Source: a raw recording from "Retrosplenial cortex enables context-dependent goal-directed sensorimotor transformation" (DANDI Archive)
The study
Thirsty head-fixed mice learn to lick for water within 1 s of a 3 ms single-whisker deflection, but only while one of two background noises plays (they alternate every 20 trials); licking after a 10 ms tone is always rewarded. The authors image the left dorsal cortex through the cleared skull.

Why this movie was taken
It is one of many recordings made to ask how context changes cortical activity from sensation to movement; this excerpt was not chosen for its content. Marker jRGECO1a (line inferred): brighter means more population calcium, but blood volume also alters brightness. One dF/F panel, -1.8% (black) to +10.6% (white), relative to each pixel's 25th percentile; no haemodynamic, motion or bleaching correction. 15 raw frames averaged per frame (about 0.15 s); 27.8 µm pixels, enlarged 2x; single cells unresolved. Anterior right, lateral up, midline at bottom; top right corner is outside the brain. Approximate positions (x, y %): whisker S1 (36,42), whisker S2 (34,26), tongue/jaw M1 (74,52), whisker M1/M2 (70,81), retrosplenial (43,90). Pink noise, whisker unrewarded: 2.9 s whisker deflection, lick ~3.3 s; 12.8 s no stimulus, no lick response; 21.6 s no stimulus, lick ~22.6 s; no water. Other movements unlisted.

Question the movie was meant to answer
Does cortical brightness change around the whisker deflection, licks and no-stimulus trials, and if so where and when?

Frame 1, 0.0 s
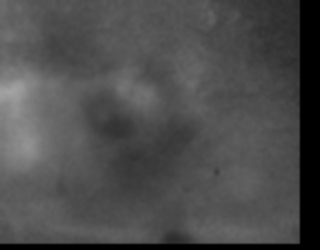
The dorsal cortex of this head-fixed mouse is quietly but unevenly active before any listed event. Most areas sit only slightly above their low baseline, while a posterior territory, probably visual cortex, is clearly brighter; a weaker patch lies just anterior to the whisker S1 site. The cortex medial to whisker S1, probably limb and trunk somatosensory areas, is dimmest, and tongue/jaw and whisker motor areas do not stand out. This pattern probably reflects spontaneous or arousal-related activity, or unlisted movement, though blood volume could contribute.

Known wiring sets the expectation. A whisker deflection reaches S1 through brainstem and thalamus within tens of milliseconds, and S1 excites S2 and whisker motor cortex; licking engages tongue/jaw M1, with other areas often recruited by movement. When neurons fire, calcium enters through voltage-gated channels and jRGECO1a brightens, pooling signals from many cell bodies and processes. The indicator's decay, plus averaging over 0.15 s, blurs the order in which areas activate.

The mouse is hearing pink noise, in which whisker deflection earns no water. The coming deflection, followed by a lick, tests whether a sensory response can be told apart from movement; the two no-stimulus trials, one with a lick and one without, help separate them.

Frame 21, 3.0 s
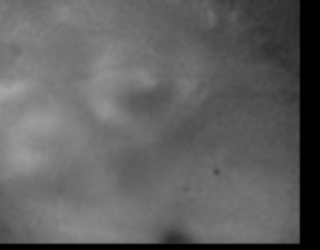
Just after the whisker deflection at 2.9 s, the whisker S1 site brightens together with much of the dorsal cortex, so a sensory response is embedded in a broader change of state. Population calcium at a compact S1 focus jumps from about 2% to 5% dF/F within 0.15 s, and a curved band joins it to S2, which rises from about 2.6% to 4.7%. Retrosplenial and medial parietal cortex gain just as much, by 2–3%, and whisker M1/M2 gains about 2%; tongue/jaw M1 gains least.

None of these areas was rising at 2.85 s, so the timing fits the deflection, although one frame cannot order them. In a related whisker task, whisking begins about 30 ms after the deflection and jaw opening at about 115 ms (PMC13346651), so early movement may already contribute before the detected lick (about 3.3 s).

Spontaneous activity complicates the reading. Beforehand, probable visual cortex peaked near 0.6 s and faded, and two foci flanked S1 at 2.7–2.9 s. The patch anterior to S1 had already lost brightness by 2.85 s and now forms a trough, so its drop is not clearly caused by the stimulus. Blood volume usually changes too slowly to explain a rise within 0.1 s of the stimulus.

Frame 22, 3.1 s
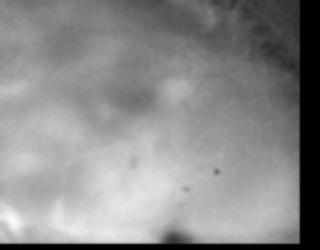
A second, larger phase of activity now sweeps the dorsal cortex, centred medially rather than on the whisker map. In about 0.15 s, population calcium in the cortex medial to whisker S1, probably limb and trunk somatosensory areas, climbs from about 3% to 8% dF/F, although it was among the dimmest territory until now. Retrosplenial cortex (4% to 8%) and whisker M1/M2 (4% to 7%) also climb steeply, and tongue/jaw M1 rises clearly but less.

The curved band over whisker S1 and S2 barely gains and loses its contrast with its surroundings. That fits a brief sensory volley overtaken by a movement- or arousal-related state, probably whisking, postural adjustment or lick preparation, since the detected lick is still about 0.2 s away. Spread of the whisker response through cortico-cortical connections could contribute. The trough just anterior to S1 persists. Farther forward, a new compact focus appears beside the tongue/jaw S1 site, probably orofacial cortex: in a related task the jaw opens and the tongue emerges 0.1–0.2 s before spout contact (PMC13346651).

Blood volume is probably too slow for this jump, but sharper vessel-like edges near the posterior midline suggest some brain motion.

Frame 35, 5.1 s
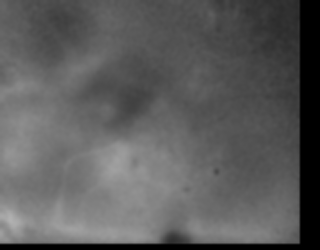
At the lick, activity concentrates in the cortex medial to whisker S1, probably limb and trunk sensorimotor areas, in two peaks and a gradual decline. Population calcium there reaches about 10% dF/F at 3.3 s, with two foci by 3.5 s, and eases to about 7.5% by 3.8 s as a third focus appears anterolaterally, perhaps in the forelimb representation. All three merge in a second surge at 4.1–4.2 s that clips the display, so its true peak is hidden. It is still about 9% at 4.5 s and reaches 5% by 5.1 s; retrosplenial cortex follows the same course at a lower level.

Coming 0.7–0.9 s after the lick, the second surge more likely reflects an unlisted body or paw movement, through motor output and returning touch and proprioception, than a whisker response. Whisker S1 stays relatively dim, apart from a small focus at 4.5 s; a strip near S2 brightens until 4.8 s. Tongue/jaw M1 forms no clear focus, but the focus beside tongue/jaw S1 is strongest at 3.3–3.5 s and fades by 3.8 s, fitting brief tongue and jaw movement or touch during the lick.

The widespread decline is slower than jRGECO1a's own decay, so firing probably wound down over about a second; a delayed blood-volume increase could darken the cortex too.

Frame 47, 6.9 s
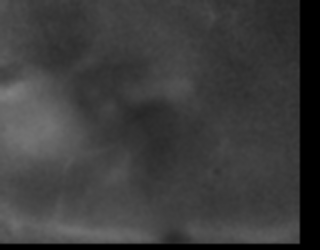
The cortex returns toward its resting pattern: the medial limb and trunk territory finishes its collapse, quickly by 5.4 s and then more gradually, until most of the dorsal surface lies near baseline. This fits the movement- or arousal-related drive having ended, with jRGECO1a unloading calcium over the first few hundred milliseconds. The slower decline may also include a delayed blood-volume increase, and the vessel outlines losing contrast by 6.9 s support some vascular contribution.

Probable visual cortex does not follow. It stands out as a compact territory by 5.7 s, peaks modestly around 6.0–6.3 s and then weakens, so its prominence owes much to its neighbours dimming. Its resemblance to the opening pattern suggests a recurring spontaneous or arousal-linked state.

Whisker S1 stays dim, but cells just anterior to it activate briefly in a curved band at 6.3 s, shrinking to a faint patch by 6.9 s. With no listed event here, this is probably spontaneous activity or feedback from an unlisted facial or forelimb movement.

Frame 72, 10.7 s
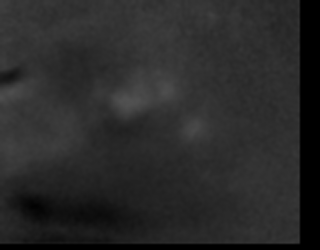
The cortex, with no listed stimulus or lick, runs through local rises and falls, as expected of spontaneous activity in quiet wakefulness, although unlisted movement could contribute. Probable visual cortex climbs to a peak near 7.5 s, and by 8.1 s its medial border has fallen below baseline. The trough lies farther anterolateral by 8.6 s, then widens until most of visual cortex reaches the display floor at 9.0–9.2 s. It recovers within about 0.3 s and is active again at 9.9–10.1 s. Such quick loss and return favour a synchronised pause in firing over blood volume.

Retrosplenial cortex dips with visual cortex at 9.2 s, rises to about 2% dF/F at 10.4 s, then drops in a band below its own low baseline by 10.7 s. A synchronised pause is plausible here too; slower blood-volume change could deepen it.

Near whisker S1, several foci light up at 9.2 s and one remains, posterolateral to the site, until 9.5 s. No deflection is listed, so local brightening there does not by itself identify a stimulus response; self-generated whisking is possible. By 10.7 s, weak foci lie just anterior to S1 and toward tongue/jaw M1, perhaps in forelimb or orofacial cortex.

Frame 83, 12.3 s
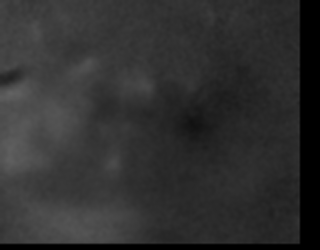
The cortex stays spontaneously active ahead of the 12.8 s no-stimulus trial, with regions switching within a few tenths of a second. Probable visual cortex brightens by 10.9 s. At 11.7 s its medial rim is brightest, and activity also spans whisker S1 toward S2. Both recede by 12.0 s, and visual cortex partly recovers by 12.3 s. With no deflection listed, this is probably internally generated, although whisking could contribute.

Just posterior to tongue/jaw M1, perhaps in forelimb or orofacial cortex, a focus peaks at 10.9 s and weakens by 11.3 s. An oblique band crosses nearby at 11.4 s, but by 12.3 s the former focus is a trough, suggesting reduced firing after activity.

Retrosplenial cortex partly recovers at 10.9 s, dips again by 11.7 s, then rises above its surroundings by 12.3 s. Such rapid reversals favour changing neural activity over the slower blood-volume contribution suggested earlier. Visual and retrosplenial cortex diverge at 11.7 s but are both raised at 12.3 s, so their opposition is not fixed.

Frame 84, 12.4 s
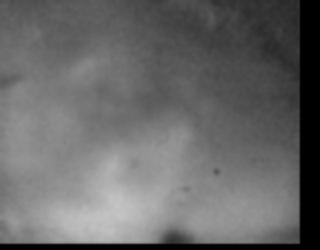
The dorsal cortex abruptly enters a widely active state with no deflection or lick listed, about 0.4 s before the no-stimulus trial begins. Within about 0.15 s, population calcium rises almost everywhere, most steeply in retrosplenial cortex and the adjoining medial limb and trunk territory, where dF/F climbs from about 0.5–1% to 5–7%. Whisker M1/M2 rises just as strongly, to about 5%, whereas whisker S1 and tongue/jaw M1 gain about 3%. The former trough posterior to tongue/jaw M1 fills in, so its reduced firing was brief.

This medial weighting resembles 3.1 s, showing that such a pattern needs neither a whisker stimulus nor a detected lick. It strengthens the movement or arousal reading of that earlier phase, although a sensory contribution then remains possible. The compact focus beside tongue/jaw S1 seen around the lick does not form here, so orofacial movement is probably weak or absent. An unlisted postural shift, whisk or arousal burst is probable. The jump is probably too fast for blood volume alone.

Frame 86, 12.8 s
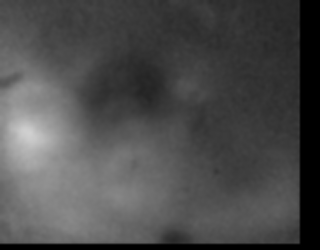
The widely active state breaks apart within about 0.4 s, leaving probable visual cortex as the main active territory. Visual cortex surges at 12.6 s to roughly 9% dF/F, one frame after the broad medial rise, while limb and trunk cortex is still strongly active. By 12.8 s the medial territory, retrosplenial cortex and whisker M1/M2 have fallen steeply, while the visual focus contracts but stays bright. Activity may have passed from retrosplenial to visual cortex through their known reciprocal connections, or a shared arousal signal, eye movement or visual input may have recruited visual cortex later.

Whisker S1 and the cortex just anterior to it dim already at 12.6 s, and the anterior part approaches baseline by 12.8 s. Reduced excitatory drive or local inhibition is plausible; this selective drop weakens the earlier suggestion of a whisk, without excluding it.

The visual surge precedes the no-stimulus trial at 12.8 s, so the trial cannot have caused it. With no lick response listed, lick execution is an unlikely source.

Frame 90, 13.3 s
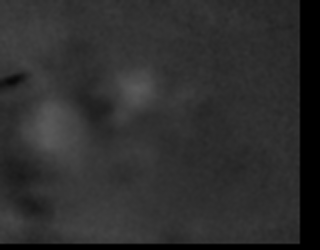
The cortex completes its exit from the widely active state, and nothing in it marks the no-stimulus trial: the decline began before 12.8 s and simply continues. Limb and trunk cortex, retrosplenial cortex and whisker M1/M2 settle near baseline. Tongue/jaw M1 stays low, consistent with no lick.

Probable visual cortex fades steadily from about 8% dF/F until 13.2 s, as expected when firing subsides and jRGECO1a unloads calcium. By 13.3 s it drops abruptly, leaving a weak focus displaced anteriorly, with troughs posteromedial to it. Neurons there may have stopped firing together, but a neighbouring vessel darkens at the same step, so motion or blood volume may exaggerate the fall.

Cortex just anterior to whisker S1 reverses from its 12.8 s trough: activity returns faintly by 13.1 s and forms a compact focus by 13.3 s, while whisker S1 stays low. Rebound from reduced firing is plausible, as is an unlisted facial movement. This patch lies clearly posterior to the focus beside tongue/jaw S1 that accompanied the lick, so it does not repeat that activity.

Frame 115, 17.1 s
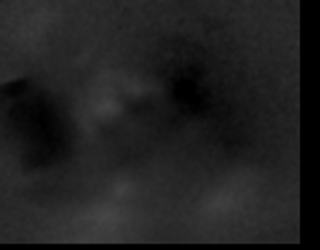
The cortex drifts through quiet-period fluctuations, with no listed stimulus or lick, until a deep lull silences a wide orofacial territory. Probable visual cortex falls below baseline by 13.8 s, is active again at 16.2–16.5 s, then drops within 0.15 s at 16.7 s and stays suppressed to 17.1 s. That speed favours neurons pausing together, probably through withdrawn excitation or local inhibition, over blood volume alone.

The patch anterior to whisker S1 persists at 14.0 s. Tongue/jaw cortex dims briefly at 14.7 s, and after weak foci return at 15.9 s a larger trough opens at 16.5 s, spanning tongue/jaw S1 and much of tongue/jaw M1. It grows to its widest at 16.8–17.0 s, below the display floor, then shrinks by 17.1 s with its core still near the floor. Orofacial cortex is known to be actively suppressed when mice withhold licking (PMC8285666), so a similar pause is plausible; blood volume or stray light at this edge could deepen it. Posterolateral cortex, perhaps auditory or lateral visual, peaks at 15.3 s although the noise is continuous.

At 17.0 s a compact focus appears at the whisker-responsive S1 site without a deflection, and whisker M1/M2 is faintly raised by 17.1 s, possibly from self-generated whisking or spontaneous coupling.

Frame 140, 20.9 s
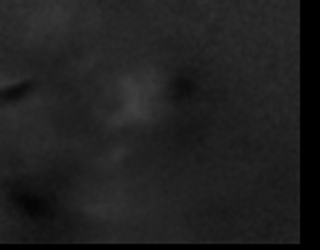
The cortex keeps alternating between local activation and lulls, with no listed stimulus or lick. The tongue/jaw lull deepens again at 17.3–17.4 s, lifts by 17.9 s and reverses into activation: tongue/jaw S1 climbs to about 2% dF/F by 18.2 s, and the activity contracts toward the forelimb side by 18.5 s before fading by 18.8 s. Rebound from reduced firing, or an orofacial or forelimb movement, could produce this.

Probable visual cortex rebounds from its suppression within about 0.6 s, stays active at 18.3 s, drops by 18.5 s, rises again at 19.6 s and then fades. Recurrent excitation and subsequent inhibition could produce such swings, as could fluctuating thalamic or arousal drive; a few irregular swings cannot establish a rhythm. A posteromedial trough near the visual–retrosplenial border appears at 18.0, 18.9 and 20.9 s, suggesting a recurring lull, though blood volume may deepen it.

Whisker S1 and cortex anterior to it form separate foci at 19.6 s; by 20.9 s a weak patch remains anterior to S1, beside a returning trough. Whisker M1/M2 has lost its earlier rise, so its pairing with S1 at 17.1 s was transient. Before the 21.6 s trial, no broad preparatory state is evident.

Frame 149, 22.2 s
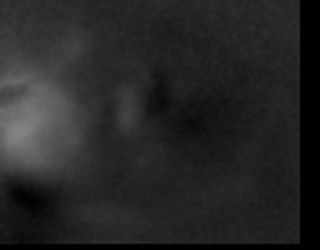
Probable visual cortex becomes strongly active on its own, while sensorimotor cortex ahead of it stays low. Activity begins near its medial edge by 21.3 s, spreads across the territory by 21.6 s, then concentrates posteriorly and climbs to about 4% dF/F by 22.2 s. Because the rise precedes the 21.6 s no-stimulus trial, the trial did not start it. Recurrent excitation, thalamic or arousal drive, or eye movement could sustain it.

Retrosplenial cortex dips at 21.0–21.3 s and recovers by 21.8 s, but the visual–retrosplenial border is again deeply low at 22.2 s, perhaps through local inhibition.

Tongue/jaw S1 and M1 fall silent twice: a broad trough opens at 21.5 s, eases by 21.8 s, then returns wider and below the display floor at 22.1 s before partly lifting at 22.2 s. Reversals within 0.15 s favour paused firing, perhaps like the orofacial suppression known from mice withholding a lick (PMC8285666); vessel-like lines within it at 21.9 s suggest blood volume or motion contributes. A small focus remains just anterior to S1 without a deflection.

About 0.4 s before the lick, tongue/jaw M1 and whisker M1/M2 show no clear preparatory rise.

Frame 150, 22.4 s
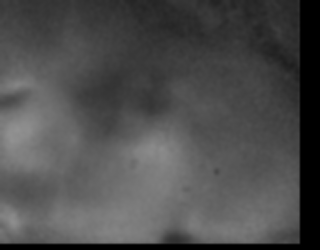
The dorsal cortex abruptly switches from activity confined to visual cortex into a widely active state, about 0.2 s before the lick and with no stimulus. Population calcium climbs most medially: limb and trunk cortex and retrosplenial cortex go from near baseline to roughly 4–5% dF/F, and whisker M1/M2 to about 3%. Tongue/jaw cortex rises by about 2–3% out of its deep lull, so the suppression ends as the burst begins. Whisker S1 gains little, and the small focus anterior to S1 loses its contrast. The visual–retrosplenial lull fills in, while visual cortex, already active, gains little.

This repeats the medially weighted pattern seen before the first lick, now without a deflection, so that earlier phase need not have been whisker-driven. Lick preparation, jaw movement before detected spout contact, or postural movement is plausible. The similar burst at 12.4 s had no lick, however, which favours a general movement or arousal state over a lick-specific command.

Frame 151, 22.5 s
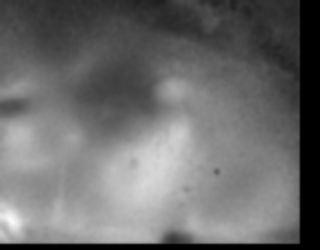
The widely active state intensifies and takes on a somatotopic shape as the lick arrives; the lick (about 22.6 s) falls at the edge of this 0.15 s average. Limb and trunk cortex nearly doubles to roughly 8% dF/F and extends anterolaterally, probably into the forelimb representation. A separate compact focus appears beside the tongue/jaw S1 site, where calcium jumps from about 2% to 6%, so orofacial cortex is probably engaged. Tongue/jaw M1 rises from about 2% to 4–5% without forming a focus, and whisker M1/M2 and retrosplenial cortex climb too.

Whisker S1 barely gains and, with the cortex just anterior to it, stands as a sharply bounded low region, so excitation is selective. Weak thalamic drive or local inhibition could spare it; strong whisking becomes less likely.

The limb and orofacial foci repeat the places active at 3.3–3.5 s, suggesting a shared movement pattern around licking: probably posture, paw, jaw and tongue movement, with motor output and returning touch combined. This averaging cannot separate activity before spout contact from touch of the spout itself. Streaks at the posterior midline and a newly distinct vessel line suggest brain motion, so the brightest spot there is unreliable.

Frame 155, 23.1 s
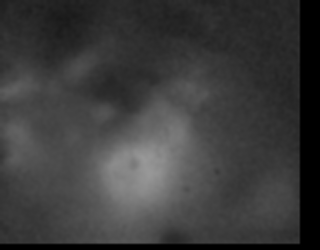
The cortex leaves the widely active state but keeps its limb and trunk territory engaged, turning a global change into a local one around the lick (about 22.6 s). Retrosplenial cortex and whisker M1/M2 fall steeply by 22.8 s, while limb and trunk cortex holds or slightly gains, to about 8–9% dF/F, before easing to about 5% by 23.1 s. Uniform jRGECO1a decay cannot explain this split, so firing there probably outlasted the global drive, sustained by paw or postural movement and returning touch and proprioception.

The focus beside tongue/jaw S1 peaks at 22.6 s and has largely faded by 22.9 s, fitting the brief tongue and jaw movement and touch of a lick. Tongue/jaw M1 declines after 22.5 s without a focus, so the clearest lick-timed local mark lies on the orofacial sensory side.

Whisker S1 stays low overall, yet a faint small focus appears at its mapped site at 22.6 s and persists without a deflection; self-generated whisker contact is possible. A strip near S2 stands out from 22.8 s, as it did after the first lick. The posterior midline spot vanishes by 22.8 s, consistent with motion.

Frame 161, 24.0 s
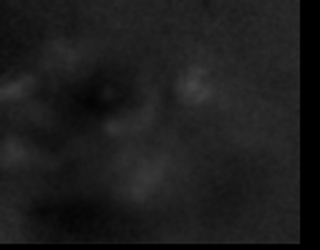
The cortex completes its exit from the lick-associated state without repeating the late surge that followed the first lick. Limb and trunk cortex falls from about 5% dF/F to 1–2% by 23.6 s, and its extension toward the forelimb representation is gone. It then holds a weak, slightly more medial focus until 23.9 s before fading, so residual firing, perhaps with postural feedback, probably briefly offset jRGECO1a's decay. No surge occurs about 0.9 s after this lick, so the one at 4.2 s is not a fixed consequence of licking, which favours an unlisted movement there.

Probable visual cortex remains raised at 23.6–23.7 s, then fades. The visual–retrosplenial border drops sharply at 23.6 s and recovers by 23.9 s before retrosplenial cortex dips at 24.0 s; such reversals suggest brief neural lulls.

Cortex around whisker S1 sinks into a deepening trough that includes the cortex just anterior to it, perhaps from reduced firing plus delayed blood volume. Farther forward, a weak patch at the lateral side of tongue/jaw S1 persists at under 1% dF/F, perhaps residual orofacial activity, standing out mainly because its neighbours dim.

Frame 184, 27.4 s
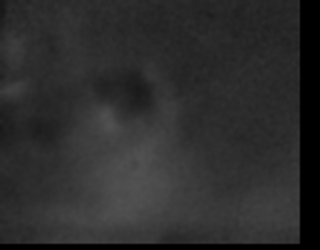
Probable visual cortex drops into its most extensive lull yet and stays low for about 1.5–2 s before activating again, with no listed stimulus or lick. The fall takes about 0.15 s at 24.3 s, together with a retrosplenial band, and by 24.6 s most of the territory lies below the display floor, so the true depth is hidden. It recovers for a single moment at 24.8 s and sinks again until about 25.8 s. So fast a fall and reversal favour neurons pausing together, through withdrawn excitation or local inhibition; a delayed blood-volume increase after the strong activity around 22–23.7 s may deepen and prolong it. Visual cortex is active again at 27.0 s, together with a patch at tongue/jaw S1, and both fade by 27.3 s.

At 26.3–26.4 s compact foci appear at whisker S1 and just posterior to tongue/jaw M1, perhaps from self-generated whisking and orofacial or forelimb movement. The S1 focus lies where the deflection response appeared and stands out more, so S1 again needs no deflection.

Retrosplenial cortex dips at 26.9 s, then rises with limb and trunk cortex to 1–2% by 27.4 s. This weakly repeats the medial pattern of the earlier bursts, probably mild arousal or postural movement, while cortex just anterior to S1 becomes a trough.

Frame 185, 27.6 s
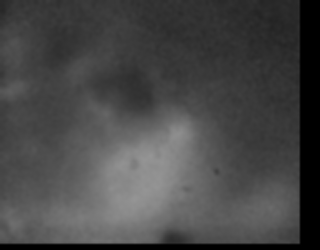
The dorsal cortex enters another widely active state with no listed stimulus or lick, so the weak medial rise at 27.4 s now looks like the onset of a larger burst rather than a mild event. In about 0.15 s, limb and trunk cortex climbs from about 2% to 5% dF/F, retrosplenial cortex to about 4% and whisker M1/M2 to about 2.5%. A focus forms at the anterolateral end of this territory, probably in the forelimb representation. Paw or postural movement, with motor output and returning touch, is plausible on top of an arousal drive. The jump is probably too fast for blood volume.

Whisker S1 and tongue/jaw M1 gain little, and cortex just anterior to S1 stays a trough, as it did in the lick-associated bursts. The compact focus beside tongue/jaw S1 that accompanied both licks is missing, so the medial burst can occur without it, perhaps because orofacial movement is weak or absent here.

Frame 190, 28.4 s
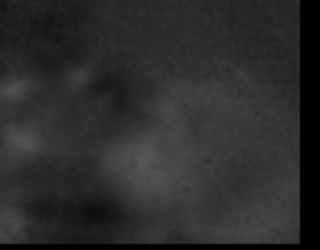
The burst holds for about 0.4 s and then breaks up, the whole medial cortex declining together at first. Limb and trunk cortex eases from 5.0% to 4.7% dF/F by 27.9 s and retrosplenial cortex in proportion, from 4.0% to 3.6%. By 28.1 s the limb activity has condensed into two foci, the probable forelimb one and a new one at the posterolateral edge, perhaps hindlimb or trunk. Only at the end do the areas part: by 28.4 s retrosplenial cortex has fallen nearly to baseline while limb and trunk cortex keeps about 2%. This split is weaker than the one after the second lick, so brief paw or postural feedback is possible, but a local retrosplenial lull could also produce it.

As the forelimb focus fades, a weaker one briefly peaks lateral to it, between whisker S1 and tongue/jaw S1, at 28.1–28.2 s, perhaps in facial cortex, although no lick is listed. Whisker S1 and the cortex beside it stay low.

The visual–retrosplenial border falls to or below baseline by 28.4 s, suggesting neurons pausing together, perhaps deepened by blood volume. Small foci in probable visual cortex persist, so the lull is local.

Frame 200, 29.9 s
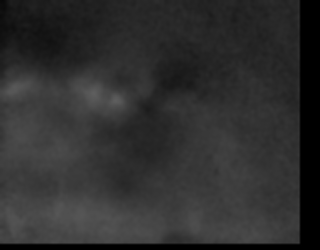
Probable visual cortex falls silent again and recovers, with a visible direction. The lull opens across much of the visual territory by 28.5 s, is deepest toward the border with whisker S1 at 28.7 s, and engulfs most of the territory below the display floor by 28.8 s. It then retreats posteriorly until visual cortex is slightly raised at 29.9 s. The rapid onset favours neurons pausing together, probably through withdrawn excitation or local inhibition; recovery over about 1 s suggests neurons resuming progressively, though blood volume may contribute. Like the 24.6 s lull, it follows a medial burst, but the 17.1 s lull had no such burst just before it, so this may be coincidence.

Limb and trunk activity shrinks to a small focus by 28.8 s and ends. The visual–retrosplenial lull fills in, and retrosplenial cortex gradually rises.

Tongue/jaw S1 peaks at 29.1 s, to about 2.6% dF/F, without a listed lick, perhaps from a jaw or other orofacial movement. It lies slightly anterior to the focus that accompanied both licks and is more diffuse. Foci then form around whisker S1 by 29.6 s, and at 29.9 s two occupy S1 and its posterior side beside an anterior trough. With no deflection, self-generated whisking or spontaneous activity is plausible.

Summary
The dorsal cortex of this mouse alternates between local, shifting activity and brief, widely active states. Excitatory networks and thalamic or arousal drive make neurons fire, calcium enters and jRGECO1a brightens; quietening lets the signal fall, with uncorrected blood volume superimposed, including perhaps a slow fall of about 3% over the first 15 s. Between bursts, probable visual cortex, retrosplenial cortex and patches around whisker S1 rise and fall over tenths of a second to seconds (10.7, 17.1, 29.9 s).

Medially weighted bursts appear at 3.0–3.1 s, around the whisker deflection and before a lick; at 12.4 s, without a listed event; at 22.4–22.5 s, around a no-stimulus lick; and at 27.4–27.6 s, again without a listed event. Limb and trunk cortex outlasts the global drive at 22.8–23.1 s, probably through paw or postural movement and returning touch. It also surges at 4.1–4.2 s, after the first lick only. Probable visual cortex falls into deep lulls at 9.2, 17.0, 24.3–25.8 and 28.5–29.4 s, and tongue/jaw cortex at 16.5–17.4 and 21.5–22.1 s.

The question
Partly. Cortical activity changes around the deflection: by 3.0 s a compact whisker S1 focus rises from about 2% to 5% dF/F and S2 follows, but retrosplenial and medial cortex rise as much, and limb and trunk cortex dominates by 3.1 s. The S1 focus recurs after deflections in other recordings of this task, including one from this mouse, and not in a calcium-insensitive one, so a sensory response is likely. One trial, sampled at 0.15 s, cannot separate it fully from movement or arousal.

Medial cortex rises before both licks (3.1 and 22.4 s), but similar bursts without listed licks (12.4, 27.6 s) argue against lick specificity. Tongue/jaw M1 rises less and forms no focus. A compact focus beside tongue/jaw S1 does mark both licks (3.1–3.5 and 22.5–22.8 s) and is absent from the two lick-free bursts. The 12.8 s no-stimulus trial evokes nothing distinct, since activity was already declining. Unrewarded pink noise alone cannot show a context effect.

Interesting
1. Limb and trunk cortex stays active as retrosplenial cortex dims (22.8–23.1 s, and only weakly at 28.4 s). This could reflect paw or postural movement following an arousal burst. The first split is clear; its cause is moderately likely at best. Paw and body video, pupil tracking and local silencing of forelimb cortex would test it.

2. Probable visual cortex drops below baseline, often within 0.15 s, and recovers over a second or more, retreating posteriorly at 28.8–29.6 s. Neurons may pause together through withdrawn excitation or inhibition. I am confident of the dimming and moderately confident of a neural cause: compact visual lulls also occur in other calcium recordings, whereas visual cortex in a calcium-insensitive recording barely departs from its surroundings. The tongue/jaw lulls are less certain, because that edge dims without calcium too. Haemodynamic correction and simultaneous electrophysiology would test both.

3. Whisker S1 stays relatively low during the 22.5 and 27.6 s bursts, yet the place that answered the deflection forms foci without one (17.0, 26.4 s). Global drive may spare barrel cortex while self-generated whisking or spontaneous activity engages it. Confidence is low to moderate with so few events. Whisker video, many trials and imaging of inhibitory neurons would test this.

